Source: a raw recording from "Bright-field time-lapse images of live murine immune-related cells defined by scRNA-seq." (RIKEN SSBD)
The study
The depositors filmed single live mouse cells in bright field, then isolated each with an automated cell picker and profiled it by single-cell RNA sequencing, which gave its type. One set covers three cell lines (T cell, leukemia, hematopoietic progenitor); the other covers primary peripheral blood mononuclear cells (CD4+ T, CD8+ T and B cells).

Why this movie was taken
It is one of many recordings pairing a cell's label-free appearance over time with its sequencing-defined type. This one is a primary CD8+ T cell; any other cell in view is of unknown type. No treatment, stimulus or control is recorded; medium, temperature and substrate are unknown. Imaging: Nikon Ti2-E inverted microscope, 20x objective, one focal plane, greyscale. Brightness is optical contrast and depends on focus; there is no reporter. 30 frames, 1 min apart, 0 to 29 min. Field 32 x 32 µm, enlarged 4x from 100 x 100 pixels (0.08 µm per pixel as shown), so fine detail is interpolated. Contrast is fixed; no frames were dropped or averaged. The crop appears re-centred on the cell in each frame (inferred), so travel cannot be read and neighbours or debris may shift.

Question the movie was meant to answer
What do the shape, outline and internal texture of this cell look like over 29 min, and do they change?

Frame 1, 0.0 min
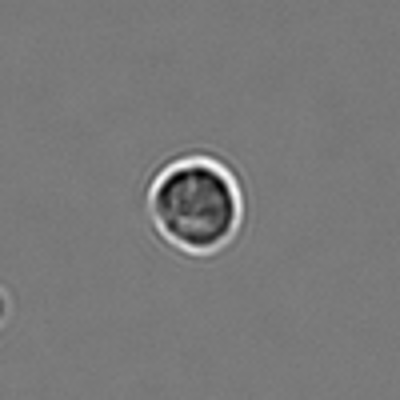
This is a primary mouse CD8+ T cell, the lymphocyte that patrols blood and lymphoid tissue for infected or abnormal cells and, once its receptor is engaged, can become a cytotoxic killer. In a resting cell of this kind, the nucleus fills most of the volume and leaves a thin shell of cytoplasm. Beneath the membrane, a cortex of actin and myosin, tied to the membrane by ERM proteins, holds the cell round. Chemokine or antigen signals can loosen and polarise that cortex, giving a leading edge and a trailing uropod. With no stimulus recorded, the movie asks whether the cell keeps its form or remodels it over half an hour, before sequencing identifies it.

At the start, the cell is compact and unpolarised. Its body spans roughly 6–7 µm, as expected of a small, unactivated lymphocyte, and it has no lamellipodium, uropod or blebs. The continuous refractile rim suggests an intact, rounded cell that has not spread. The outline is slightly flattened along one lower flank, so cortical tension may not be perfectly even. The mottled interior probably reflects mostly nucleus and clumped chromatin, with organelles squeezed around it, but bright field cannot separate these. A second object at the field edge is unidentified.

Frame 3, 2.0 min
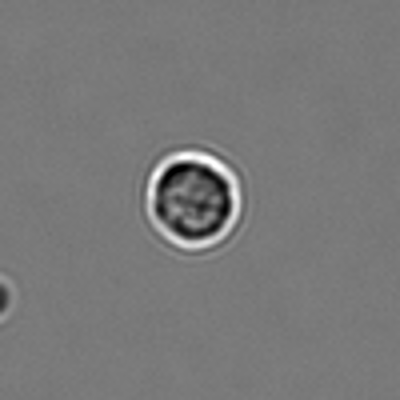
The CD8+ T cell stays compact and unpolarised, but its surface and interior are not static. Its overall size holds steady, while its shape shifts from minute to minute. At 1 min it is a little over a tenth longer than wide, with a straighter upper-left side and a broad, dim-rimmed lower-left end. By 2 min it is nearly round again, with that end's rim restored and the upper-right and lower-left flanks flattened. The broad end has no thin sheet or neck and lasts for one frame only, so nothing here amounts to a leading edge or uropod.

The internal pattern also differs in each frame, with pale patches and dark bands rearranged within a minute. A cell that is loosely attached or unattached could simply be rolling, carrying its nucleus and any facets with it. Alternatively, small local changes in actomyosin tension could be bending the cortex while organelles move beneath it. A slight focus change could alter the texture too, but would less easily move the facets. Minute-spaced images cannot separate rolling from active remodelling, so the uneven cortical tension suggested earlier remains only one possibility.

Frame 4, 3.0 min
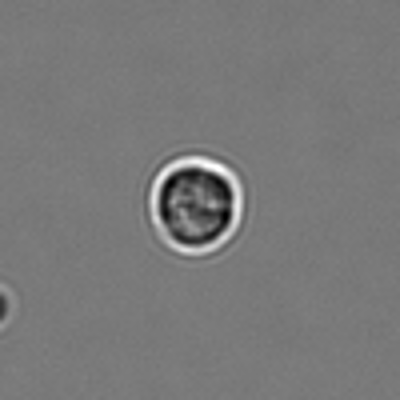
The CD8+ T cell barely changes form over this minute and stays compact, without spreading or polarising. Its length still exceeds its width by only about 5%, and its size is unchanged. The upper-right flattening is a little shorter and the opposite lower-left flank a little more curved. A slight evening-out of actomyosin tension around the cortex could produce this, but so could a small tilt, and the change is too small to call a relaxation.

Unlike in the earlier frames, some landmarks carry over: the upper-right flattening stays in roughly the same place, and a dark band still crosses the middle of the cell. That makes a large roll less likely during this minute, but not a small one. Around the band, the pale patches have regrouped, with one on the right now more distinct. Organelles shifting around the nucleus, or a slightly different focal level, could explain that; the patches cannot be assigned to particular structures.

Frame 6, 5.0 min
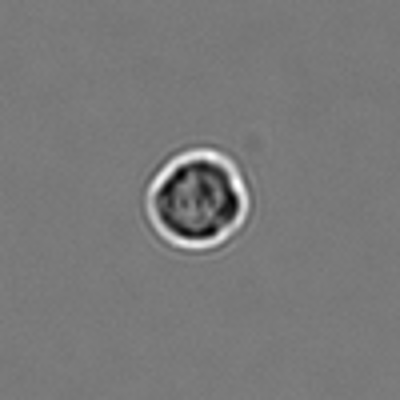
The CD8+ T cell passes through a nearly round form at 4 min, its length and width then differing by only about 4%, and becomes more angular by 5 min. The near-round form is interrupted by a flat along the bottom, which is gone by 5 min, when the upper-left flank is straight and the right side forms a low, broad lobe between two shallow indentations. Overall size changes little.

Inside, a rounded, paler region now stands apart from a dark crescent filling the lobe. The pale region is probably the nucleus and the crescent cytoplasm gathered to one side, where resting lymphocytes often keep their centrosome and many organelles. Uneven actomyosin tension could push cytoplasm toward a softer stretch of cortex, or a roll could bring an existing cytoplasm-rich side into profile; the wholesale change in internal pattern keeps rolling plausible. The lobe lacks the thin sheet of a lamellipodium and the narrow neck of a uropod, and one frame cannot show that polarity is being established.

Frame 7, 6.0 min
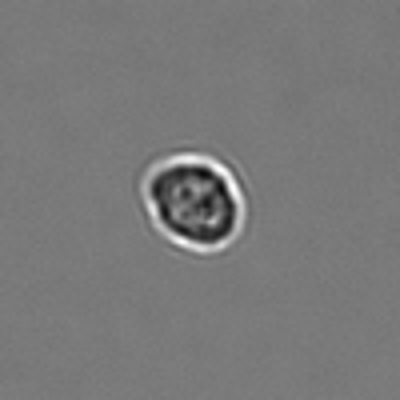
The CD8+ T cell has become a short oval, its clearest departure from roundness so far, and the right-hand lobe of a minute ago no longer stands out. The upper-left flank, straight at 5 min, now bulges into one blunt end, while the upper-right and lower-left sides lie flatter, so the cell is roughly a fifth longer than wide. Actomyosin tightening along the flanks would squeeze a cell of nearly constant volume outward at both ends, but a roll showing an already oblong cell side-on would look similar. The lobe may have been drawn in, or a clockwise turn may have carried it into the lower-right end. In either case it has not developed into a leading edge or uropod.

The dark crescent has given way to a more even dark border around a mottled pale centre. If that centre is the nucleus, its dark spots could be the clumped heterochromatin typical of mouse nuclei, though overlying organelles would fit too. Both ends remain blunt and smooth, so the cell has an axis but no evident front or rear.

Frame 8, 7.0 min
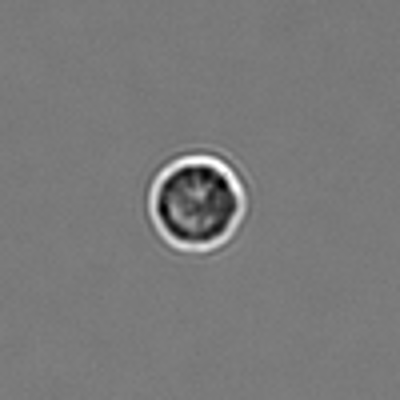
The CD8+ T cell has returned to a nearly round form within a minute, so the oval was a passing shape and not the start of stable polarity. Its diameter now falls between the oval's length and width, as expected if flank tension eased and a cell of constant volume rounded up. In lymphocytes, cortical actomyosin can rearrange within seconds to minutes, so this pace is plausible. A roll that foreshortened an oblong cell could give almost the same outline.

Rounding is incomplete: the right side keeps a low, blunt corner between two flatter stretches, resembling the 5 min lobe but much smaller. It has no thin sheet or neck, so it is not a clear front or uropod.

The discrete dark spots of the previous minute have given way to pale streaks and patches inside the dark border. Since presumed heterochromatin clumps would not normally dissolve this fast, rotation, moving organelles or a focus shift explains the change better.

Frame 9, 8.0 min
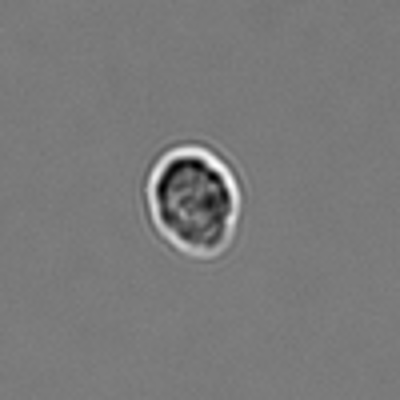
The CD8+ T cell elongates again, and its two ends differ more clearly than before. The upper end is broad and rounded, while the lower-right end tapers to a blunt lobe bounded by a small notch on the right flank and a flattened lower-left side. The cell is now about a quarter longer than wide, longer and narrower than at 7 min, as expected if actomyosin tightened around the flanks and pushed cytoplasm toward a softer end.

The long axis lies about 30° from its direction at 6 min, so the cell is not simply squeezing again along a fixed axis. The interior can be matched to that of 7 min with a modest clockwise turn of about 20°, too little to carry the right-hand corner of 7 min round to the lobe. That favours real deformation over an in-plane turn, although a tilt out of the plane could still help, and a rigid, simply rounded body would not account for the notch.

Pale streaks fill the lobe and its dark border is weak, so it is probably cytoplasm rather than a clear, newly formed bleb. Its dimmer rim could mean that it is thinner or lies at another height. An early uropod is possible, but the lobe must persist to support that.

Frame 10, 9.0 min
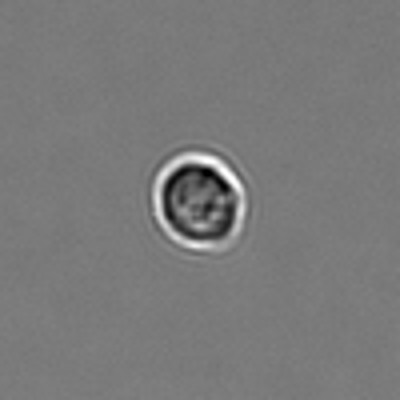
The CD8+ T cell is drawing its lower-right lobe back in but has not finished. The lobe now stands out by a little over half as much as at 8 min, and the cell is still about an eighth longer than wide along a similar axis. The notch beside the lobe has gone, leaving a low, weak-rimmed corner. Cytoplasm is probably flowing back as cortical tension evens out. The projected area shrinks by somewhat under a tenth, which fits an elongated cell rounding up at constant volume, but tilting that foreshortened the long axis would do the same.

Tension, or the viewing angle, is still uneven: the upper-right flank is now distinctly straight and ends in a blunt right-hand corner. A lobe seen in two frames and already shrinking is weak support for an early uropod.

The dark border is again nearly continuous, broken mainly at the right corner, where pale material reaches the rim. This could be organelle-bearing cytoplasm beside the nucleus, but bright field cannot identify it.

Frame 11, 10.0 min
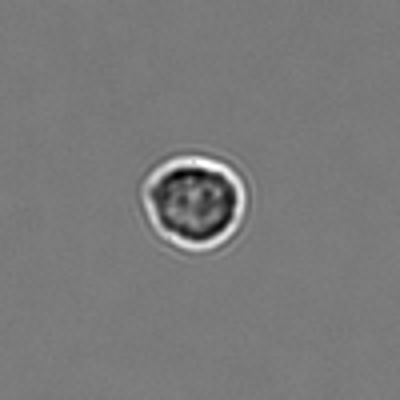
The CD8+ T cell now points a different way: a blunt corner stands out on its left side, while the right and lower-right flanks, where the earlier lobe and corner lay, have rounded out. That lobe is now fully gone, after showing in two frames only. The cell is about a tenth longer than wide, and its long axis has swung by roughly 40° since 9 min to lie nearly side to side, so it is not squeezing repeatedly along one axis. Softer spots in the cortex may be arising at changing sites, as expected without a fixed polarity cue. Alternatively, the cell has turned: a half-turn would carry the right corner and its flat flank to the left, but the interior does not clearly follow.

The new corner contains dark grey material beneath a dimmer rim, probably a small wedge of cytoplasm, with no thin sheet or neck to mark a front or uropod.

Discrete dark spots again lie in the pale centre, as at 6 min. If they are heterochromatin clumps, rotation or focus could hide and reveal them, though organelles remain possible.

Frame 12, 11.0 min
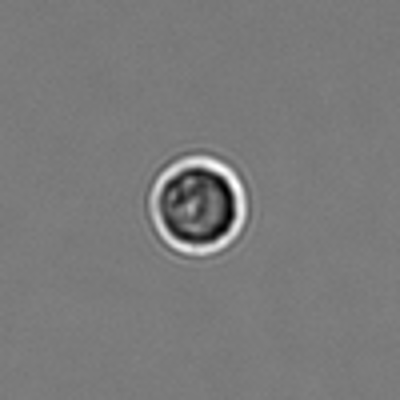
The CD8+ T cell rounds up into the smoothest outline seen so far, so the left corner of 10 min, like the earlier lobes, lasted no more than a minute or two. The corner and neighbouring facets are gone, and height and width now differ by only a few percent. Actomyosin tension evening out around the cortex would draw the wedge of cytoplasm back and round the cell at nearly constant volume. A turn that pointed the corner toward or away from the viewer could also hide it, so rolling is not excluded.

The interior has become lopsided. Dark bands and pale patches gather toward the upper left, near the former corner, while the right side is an even grey beneath a thick dark border. The textured side may hold organelles next to an eccentric nucleus, but a rounder, taller cell would also meet the focal plane differently, so the change need not mean that organelles moved. The loss of the discrete spots again argues against reading them as fixed landmarks.

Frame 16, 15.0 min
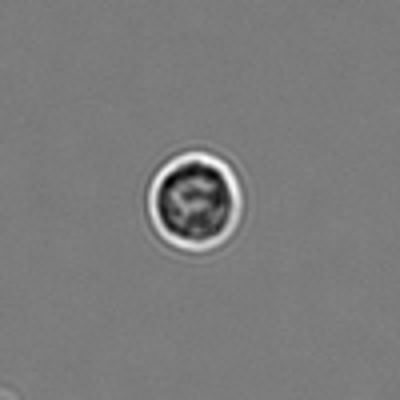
The CD8+ T cell pushes out one lobe and draws it back, probably by cortical remodelling combined with turning. At 12 min it is nearly round, and its projected area is about a tenth smaller than a minute earlier or later. By 13 min a broad, dim-rimmed dome caps its upper end, standing about 0.8 µm above the rest of the outline. The dome is only slightly lower at 14 min, beside a flat upper-right flank, and has shrunk to a slight point by 15 min.

Pressure pushing cytoplasm through a weak stretch of cortex, until actomyosin rebuilds there and contracts, would give such a bulge. It is slow for a bleb, though: in cytotoxic T cells short of Arp3, blebs grew in about 19 s and retracted in about 32 s [PMC7028084]. At 13 min a dark arc crosses the dome's base, perhaps the nuclear edge or the old cortex. The interior changed wholesale from 12 to 13 min, so a tilt could have helped bring the dome into view. From 13 to 15 min a dark central patch capped by a pale arc stays recognisable but turns clockwise, by roughly 50° in all. The last 25° of this, from 14 to 15 min, carries the outline with it. The dome nevertheless shrinks near the top of the cell, so an in-plane turn alone cannot explain its loss. The lobe forms no stable front or uropod.

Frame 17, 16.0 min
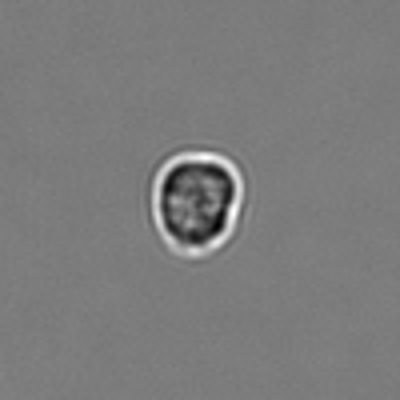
The CD8+ T cell deforms again as soon as the upper bulge is gone, and now narrows toward the opposite end. The slight point on top has flattened into a broad shoulder, the right flank has gained a shallow indentation, and the lower end tapers, leaving the cell about 15% longer than wide. A local band of actomyosin tightening at the right flank could dent the cortex there and push cytoplasm toward the lower end, where the rim is broader and dimmer, as if a thin cap of cytoplasm lay slightly out of focus.

This shape resembles that at 8 min, with a broad upper end, a notched right flank and a tapered lower end. Either the cortex yields repeatedly in a similar way, or the cell keeps a groove that turns in and out of profile. The loss of the dark central patch and its pale arc leaves a roll possible. No lamellipodium or narrow uropod has formed, so the taper is not yet evidence of polarity.

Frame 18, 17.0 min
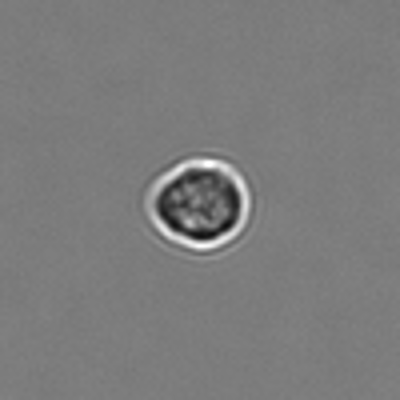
The CD8+ T cell exchanges its lower taper for a blunt one on the left, so the narrowing at 16 min did not settle into a fixed cell axis. The lower end has rounded, the right-flank dent has gone, and the upper-left flank is now straight to slightly hollow, with a shallower dent at the lower left.

A quarter turn is one possibility: length and width are nearly unchanged but have swapped directions, the dim, broad rim has moved with the taper, and the right-flank dent could have become the lower-left one. The interior does not follow such a turn, however, and the two outlines resemble each other no better than those of unrelated minutes, so the turn is not established. Alternatively, cortical tension eased below while actomyosin tightened beside the new corner, pushing cytoplasm left.

The corner resembles that at 10 min, with no thin sheet or narrow neck. Reorientation of an already uneven cell and fresh remodelling cannot be told apart here.

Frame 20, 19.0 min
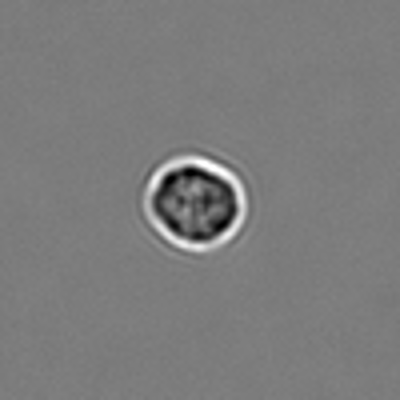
The CD8+ T cell rounds up, then becomes angular again, and in between shows a second sign that its cortex is being remodelled. By 18 min the left corner is gone and the projected area has shrunk slightly, as expected when an oblong cell rounds up. On its right side, however, the dark border gives way to a thin, pale crescent under a dim rim, ending at a small notch beside a dark spot.

This could be a shallow bleb, with membrane lifted from the cortex and filled by organelle-poor cytoplasm, although a small fold above or below the focal plane would look similar. By 19 min the crescent is gone, the border is continuous and the upper-right flank is flat. A flat flank also followed the 13 min dome, so actomyosin may rebuild beneath such bulges and pull them in, but a roll could hide the crescent too.

Two dark spots now lie in the pale centre, still unassignable to chromatin or organelles. No front or uropod has formed.

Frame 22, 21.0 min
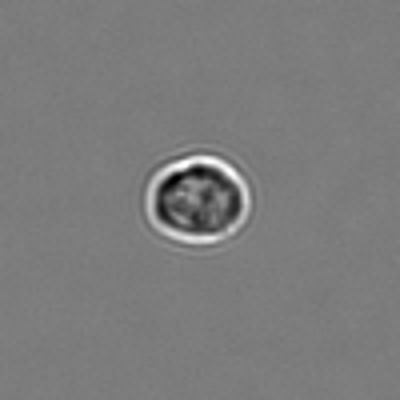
The CD8+ T cell turns, then becomes a short oval. From 19 to 20 min the internal pattern matches closely after a turn of about 45° anticlockwise: the right-hand one of the two dark spots moves to the upper right and remains as the prominent one. The same turn would carry the flat upper-right flank to the upper left, where a slightly hollow flank now lies beside a blunt left end. Turning therefore accounts for much of this new outline. The hollow is deeper than the flat it probably came from and the right side is now straight, so the cortex, or the tilt, has also changed.

By 21 min the hollow has shallowed to a nearly straight flank while the right side has bulged outward, leaving the cell about a fifth longer than wide. Actomyosin tension easing at the right and tightening along the upper and lower flanks would do this, though a tilt could too. The prominent dark spot has blurred into streaks and the interior can no longer be followed, which favours some tilt or focus change in this second minute. The 17 min shape was similar, so the cell may carry a lasting uneven surface that turns in and out of view. Both ends stay blunt, so no front or uropod is evident.

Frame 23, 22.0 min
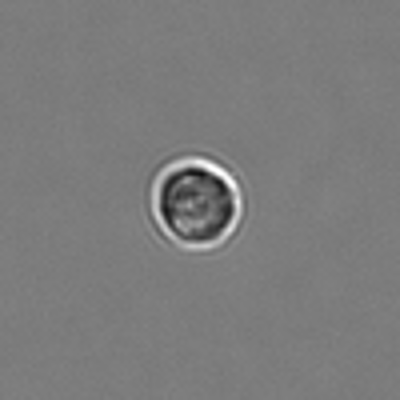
The CD8+ T cell rounds up from its short oval within a minute, and the flattened, formerly hollow upper-left flank is lost. The cell's height and width now nearly match, though it remains somewhat under a tenth longer along one diagonal, and its projected area has shrunk by somewhat under a tenth. A turn in the image plane alone would have kept the oval's length, so either cortical tension evened out and rounded the cell at constant volume, or the cell tipped its long axis toward the viewer.

The upper-right flank is flat again, ending at a small break in the dark border on the right. A local actomyosin band could hold that flank straight, but the former hollow seen from another angle would also fit. Inside, the coarse streaks have given way to fainter, roughly ring-like texture, possibly around the nucleus, which favours some tilt or focus change. No front or uropod has formed.

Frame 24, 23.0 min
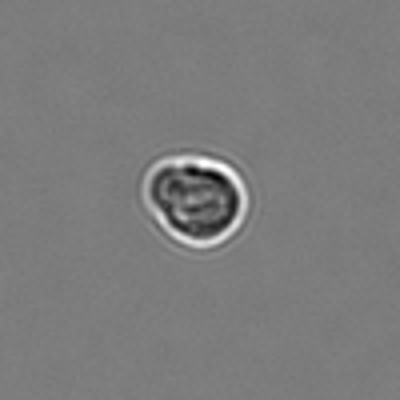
The CD8+ T cell pushes a broad, blunt lobe out at its upper left and becomes clearly elongated within a minute of rounding up. The lobe stands more than 1 µm above the rest of the outline, and the cell is about a quarter longer than wide. A shallow notch on the lower-left flank and a break in the dark border beside a dark spot at the top bracket the lobe's base, like a slight waist. A partial band of actomyosin tightening there could squeeze cytoplasm through a softer stretch of cortex, while the upper-right flank, flat at 22 min, relaxes into a curve.

The straight lower-left side and a pale patch inside it seem to stay in place, but the interior as a whole has become banded and cannot be matched to that of 22 min. A tilt that brought an existing lobe into profile therefore remains possible, and would also fit the projected area, which is larger by about a tenth. The lobe contains dark and pale texture, so it is probably not a fresh, organelle-free bleb. Its dimmer rim may mean it is thinner or lies at another height. It lacks a thin sheet or narrow neck, and earlier lobes withdrew within minutes, so polarity is not yet shown.

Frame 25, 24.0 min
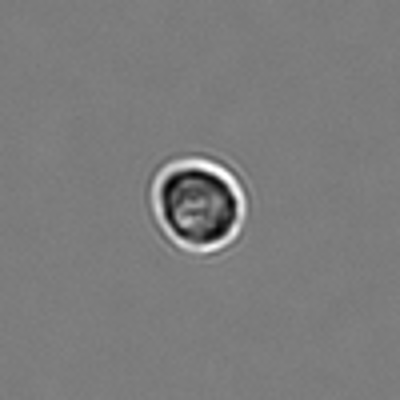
The CD8+ T cell is pulling its upper-left lobe back in: about half of the lobe's height has gone within a minute, leaving a blunt, dim-rimmed upper-left end and a cell still about 15% longer than wide along that diagonal. The notch and the break at its base have gone together, and the dark border now runs almost unbroken across the lobe. Relaxation of a partial actomyosin band at the waist, with tension evening out over the lobe, would let cytoplasm flow back into the body. So fast a decline does not suit a stable front or uropod.

The interior makes a large roll less likely than in most earlier changes. The pale patch at the lower left, the dark band above it and the next pale patch keep their order and rough positions while the outline changes. With the withdrawal after 13 min, this is among the better evidence for real cortical remodelling. The projected area shrinks by somewhat under a tenth, as expected if the cell became rounder and taller at constant volume, though a small tilt could contribute. The thicker border could also reflect a focus change.

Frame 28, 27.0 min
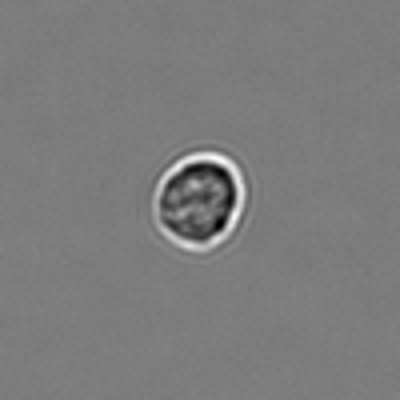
The CD8+ T cell finishes withdrawing its lobe, stays compact for about a minute, then becomes angular again. At 25 min the upper-left remnant has flattened out, and the cell is slightly wider than tall, with a flattened upper-right flank. By 26 min it is similar, still about 5% wider than tall, apart from a small notch near the top. Cortical tension has probably evened out without settling into a lasting resting shape.

By 27 min the cell is about 15% longer than wide along the diagonal from upper right to lower left, with a shallow dent at the lower right, a flatter upper-left flank and a blunt, dim-rimmed lower-left side. Actomyosin tightening along the two flanks could squeeze cytoplasm toward the ends. The interior from 24 to 25 min partly fits a clockwise turn of about 20°, but its pattern also changes, so a focus change or tilt remains likely there. A dark central band at 26 min may continue, tilted, into 27 min, which would suit a modest turn plus deformation. The new bulges lack a thin sheet or narrow neck, so polarity is still not evident.

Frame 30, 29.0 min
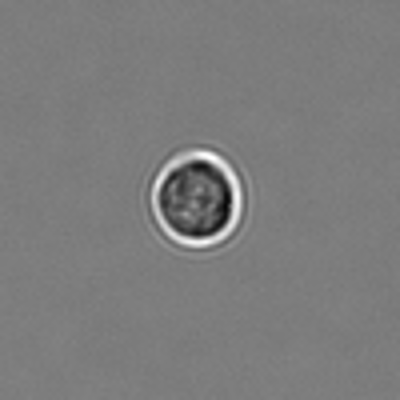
The CD8+ T cell becomes rounder and smoother once more, so the angular form of 27 min was as brief as those before it. By 28 min the lower-right dent has softened to a faint flattening, and the cell is somewhat under a tenth longer than wide, as expected if actomyosin tension evened out and cytoplasm flowed back. By 29 min it is no more elongated, but its slight long axis has shifted from the diagonal to upright, with flatter upper flanks meeting at a blunt top and a broader, dimmer rim at the upper left. Renewed tension along those flanks would explain this, but so would a turn or a small tilt. The coarse interior bands give way to a central dark spot and then to finer mottling, so rotation or a focus change remains likely.

Over 29 min, the cell keeps roughly its starting size and an intact rim, without obvious swelling or sustained blebbing. Its projected area averages about 5% less in the last ten minutes than in the first ten, a drift smaller than its minute-to-minute swings and too small to read as loss of volume. Its outline changes repeatedly, probably through both cortical remodelling and turning, but no front or uropod persists. That fits an unpolarised lymphocyte, although shape alone cannot establish its activation state.

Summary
A circulating CD8+ T cell is mostly nucleus in a thin shell of cytoplasm, held round by a contractile actomyosin cortex. Polarising signals would be expected to give it a lasting front and uropod. This cell instead stayed compact, about 6–7 µm across, and repeatedly deformed and recovered. It became oval at 6 min, nearly round at 7 min, tapered at 8 min and smoothly round at 11 min. The 8 min lobe had partly withdrawn at 9 min and was gone by 10 min. A dome appeared at 13 min and had withdrawn to a slight point by 15 min. A thin crescent showed at 18 min, a short oval at 21 min and a broad lobe at 23 min, which was half withdrawn at 24 min and gone by 25 min. Further angular and rounder phases followed, ending close to round at 29 min.

Uneven cortical tension, pushing cytoplasm toward softer stretches, probably caused some of these changes. Turning certainly contributed at times: the interior turned by about 25° from 14 to 15 min and about 45° from 19 to 20 min. In many other minutes internal landmarks were lost, as tilt or a focus change would do. The forces themselves were not seen.

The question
The movie answers partly. It shows clearly that the cell is small and rounded with an intact refractile rim, and that its outline changes within a minute, with no lasting trend in shape. Its projected area drifts down by about 5%, less than its minute-to-minute swings. Compare the near-round cell at 7 min, the slight point at 15 min, the oval at 21 min and the nearly round cell at 29 min. Internal texture also changes, from streaks (7 min) to a dark patch under a pale arc (15 min) to fine mottling (29 min). It does not show clearly why: one focal plane at one-minute intervals cannot fully separate remodelling, rotation and focus, or identify organelles. One cell cannot define a CD8+ appearance: another CD8+ T cell filmed for this set, on the same plate by its file name, alternated between round and strongly elongated forms with necked or ragged protrusions, which this cell never made.

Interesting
1. Lobes form and withdraw over about two minutes without lasting polarity (8–10, 13–15 and 23–25 min). They could be spontaneous cortical instabilities or bleb-like bulges, though they are slower than the half-minute bleb retraction measured in Arp3-depleted cytotoxic T cells [PMC7028084]. I am moderately confident that some remodelling is real, because the lobes shrink in ways an in-plane turn cannot explain. Fast three-dimensional imaging of membrane, F-actin and myosin, with and without myosin II inhibition, would test this.

2. The cell turns in the image plane while it deforms, most clearly at 14–15 and 19–20 min, so a flat flank can move round the cell without new contraction there. Similar notched or hollow-flanked shapes recur (8 and 16 min; 17 and 21 min) and might be a lasting groove turning in and out of profile, but they resemble each other no more than unrelated frames do. Confidence is moderate for the turns and low for a groove. Labelling the nucleus and tracking surface-bound beads in three dimensions would separate a groove from repeated deformation.

3. The projected area shrinks by up to about a tenth when the cell rounds up (17–18, 21–22 and 23–24 min), but also between two already round frames (11–12 min). Height rising at constant volume, tilt, focus or a small volume change could each contribute, and rounding alone does not explain the 11–12 min drop. Confidence in the cause is low. Volume measurement by fluorescence exclusion, alongside z-stacks, would distinguish them.

